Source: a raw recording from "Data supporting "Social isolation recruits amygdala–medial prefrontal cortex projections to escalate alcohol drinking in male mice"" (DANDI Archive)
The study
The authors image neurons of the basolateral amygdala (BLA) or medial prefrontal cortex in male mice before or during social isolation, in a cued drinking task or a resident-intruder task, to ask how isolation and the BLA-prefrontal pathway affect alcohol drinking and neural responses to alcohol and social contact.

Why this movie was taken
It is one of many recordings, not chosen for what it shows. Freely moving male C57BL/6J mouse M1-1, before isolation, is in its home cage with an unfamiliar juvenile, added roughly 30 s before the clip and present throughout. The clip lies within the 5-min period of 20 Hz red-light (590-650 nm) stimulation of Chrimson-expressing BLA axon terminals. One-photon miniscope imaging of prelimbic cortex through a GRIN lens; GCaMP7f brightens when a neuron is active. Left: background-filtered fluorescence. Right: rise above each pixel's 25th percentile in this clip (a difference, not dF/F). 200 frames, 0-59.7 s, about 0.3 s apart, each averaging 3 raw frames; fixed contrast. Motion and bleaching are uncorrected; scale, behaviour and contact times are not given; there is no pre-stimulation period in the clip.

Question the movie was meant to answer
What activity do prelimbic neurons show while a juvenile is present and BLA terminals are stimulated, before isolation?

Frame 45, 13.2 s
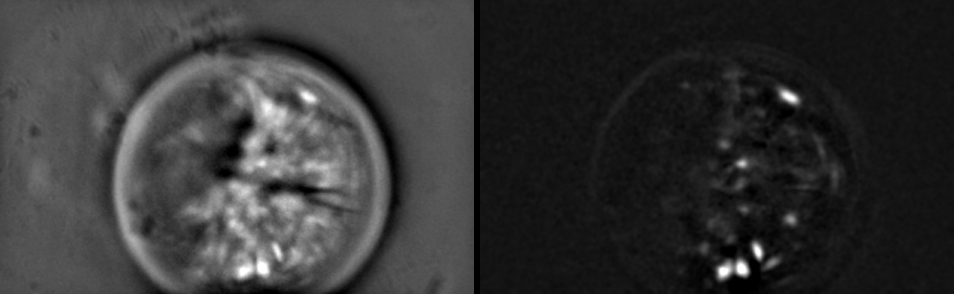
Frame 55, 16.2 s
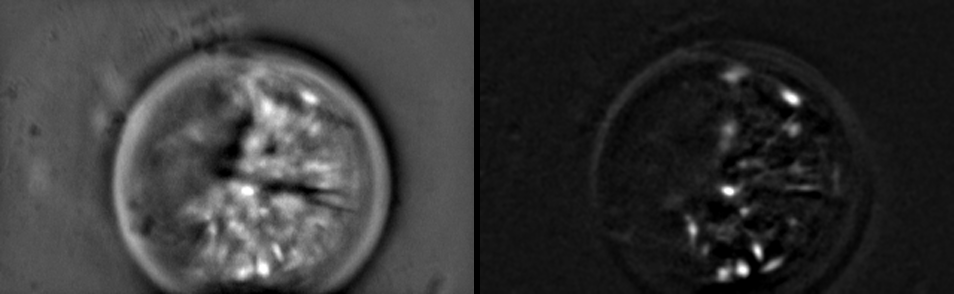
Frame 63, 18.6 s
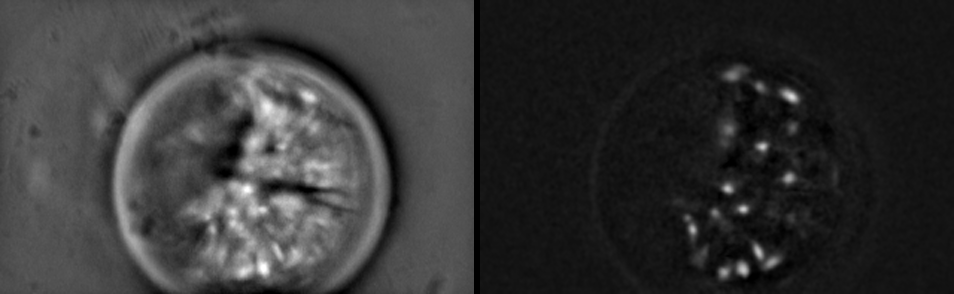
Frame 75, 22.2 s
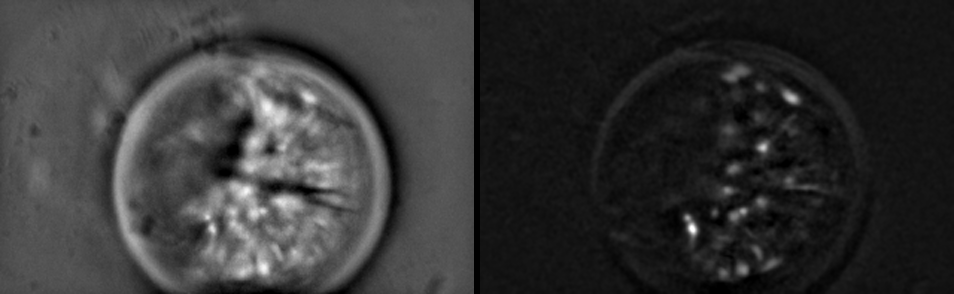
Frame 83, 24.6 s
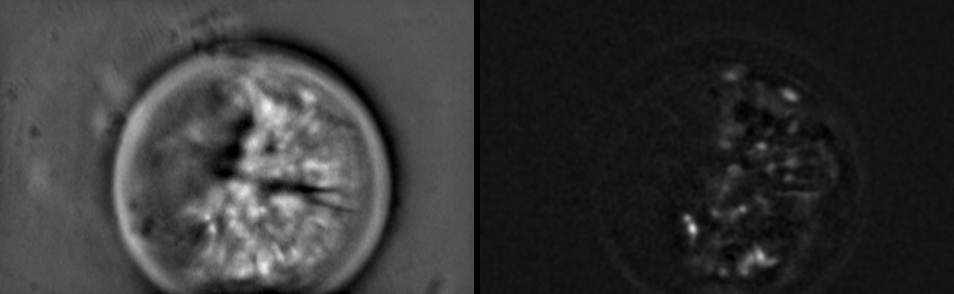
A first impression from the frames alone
Local relay among packed central neurons, with most members used twice. Seen: the brightest central signal moves among adjacent sites: one cell at 13 s, again at 27 s; its neighbour at 28-33 s; a third at 33-48 s; one just below at about 49.5 s (a site also active near 21 s); the second again at 52.5 s; then the lower cell from 54 s. Overlap occurs (second and third near 33-37 s), so exclusion is not strict. Inference: one or two cells dominate this small patch at most moments, which would fit local lateral inhibition, adaptation with shared drive, or independent sparse firing sampled in a dense patch. The notes described individual handovers, not the minute-long pattern.

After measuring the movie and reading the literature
Neighbouring neurons take turns only by chance
Five tightly packed prefrontal neurons do light up one after another over a minute, but no more neatly than the same five signals slid randomly in time, and at one point three of them are lit together.

Untested first: cause. There is no interneuron silencing, no contact times and no pre-stimulation period, so neither inhibition nor a role of BLA stimulation can be tested here. What can be tested is whether the apparent relay exceeds chance, and in this patch it does not.

Seen: a small group of touching prelimbic neurons beside the vessel branch does brighten in turn. Demixing gives five sources, and the brightest moves D, A, D', A, B, C, D', B, D', D. They are separate footprints, with sub-pixel shift estimates. Two details change the picture. A fires a third time, near 50 s, and B starts with it; at 51.0 s D', A and B are all lit (0.92, 0.54, 0.42 of maximum). C's 'two uses' are one bout with three peaks.

Tested: sliding each trace independently in time keeps bout lengths and destroys relations. The real patch matches these scrambles in 6 of 6 summaries: mean correlation 0.004 against -0.014, overlap 29% against 31%, one or two cells lit in 58% of frames against 55.5%. Strict exclusion would have been seen in 98% of simulations with the same event counts. Across five movies 6 of 139 compact foursomes overlap less than the 5% limit, which is chance.

Against this reading: by mean correlation 13 of 139 foursomes, and 4 of 24 in this movie, are low, above the 5% expected; A-D dominance tops the 24 compact sets; and half-to-three-quarters exclusion would be missed in most cases (power 20-28%). The stored movie looks spatially band-pass filtered, and a simulated high-pass alone shifts the mean correlation by -0.079, close to the patch's A-D value of -0.081, so processing could produce the weak negative correlations. It could not produce the order of separate bright cells. Averaging three frames to 0.3 s hides any faster interaction. Choosing one minute, and this patch by eye, favours a striking order.

Independence is also not strict in the other direction. Cells 6-9 px apart start together more than shuffles in 3 of 5 movies, but not at 9-15 px in any; split cells or crosstalk may explain this. In 16131770, 6 of 31 foursomes are more co-active than shuffles. Neither is a relay.

The passages of the source paper that I read contain population, decoding and ensemble analyses, and no neighbour timing. The nearest paper opened, PMC11905346, found near-neighbour facilitation with a more distant suppressive surround in other areas, which does not favour inhibition at this scale. Nothing is left as new beyond a null result for one patch.

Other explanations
1. Weak local competition among the packed cells (about 6%). For: C-D r -0.38, A-C r -0.31; 4 of 24 foursomes low in r. Against: 3 of 10 pair correlations reach +0.2 or more (A-B +0.25, B-C +0.21, D-D' +0.59); A and B start together about 50.2 s on top of D'; neighbour follow-on events 0.9-6 s at 9-15 px are 56 against null 53.6 (39-70) here, and within the 5-95% range in 5 of 5 movies. Mechanism untested: no interneuron silencing.
2. Shared drive with adaptation, or behaviour-linked groups (about 10%). For: D', D, A and B start within about 2.5 s at 48-50.4 s; synchrony at 6-9 px exceeds the 95% limit in 3 of 5 movies (16 vs 5.0; 40 vs 15.5; 20 vs 7.2), though not at 9-15 px in any of 5. Foursomes in 16131770 lean co-active (6 of 31 above the 95% overlap limit). Against: 6-9 px is about one cell width, so split cells or crosstalk could do this. Contact times are not stored, so this cannot be tested.
3. The order produced by crosstalk, focus shift or motion (about 4%). Against: five separate footprints with separate rise times and sub-pixel shift. D' is broad and may be defocused; part of D-D' r may be leakage.

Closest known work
Nearest opened: PMC11905346 (passages): photostimulating single excitatory cells in auditory and parietal cortex gives a positive effect on close neighbours and a diffuse suppressive surround. Same subject (local influence between cells); differs in being causal, in other areas, and near-field positive rather than inhibitory.
PMC13633117 and PMC10984017 (opened, passages): same dataset and task; no neighbour timing.
PMC7604497 (opened, passages): model of single-neuron perturbations citing feature-specific suppression in V1; shows competition is plausible.
PMC8118626 (opened by word search only, no match; abstract): correlated prefrontal activity in social behaviour.
PMC11134306 (opened by word search): prefrontal NE and Ca2+; the distance analysis found concerns NE.
PMC13735391 (abstract only): local synchrony in BLA.
Left as new: nothing beyond a null result for one patch.

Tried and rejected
First script failed on an import. Whole-frame registration saw only the fixed lens rim; tissue windows were used, but left and right estimates disagree (r -0.43, -0.34), so no correction was applied. Plain pixel traces were replaced by demixed ones because D and D' leak. The demixing check (bias +0.009 +/- 0.013, 12 runs) did not include the spatial filter; adding a high-pass gave -0.079, so small negative correlations were not taken as inhibition. Pair correlation at 9-14 px is negative in 3 of 5 movies (-0.067, -0.045, -0.088), about zero or positive in 2 (0.001, +0.039). Neighbour follow-on in 16131762 (229, null 192.7, 95% limit 227) fell inside the range at 9-15 px (127, limit 128) and so was not kept. In 16131797, distant pairs exceeded the follow-on null (2884, limit 2740), a field-wide effect rather than a local one.

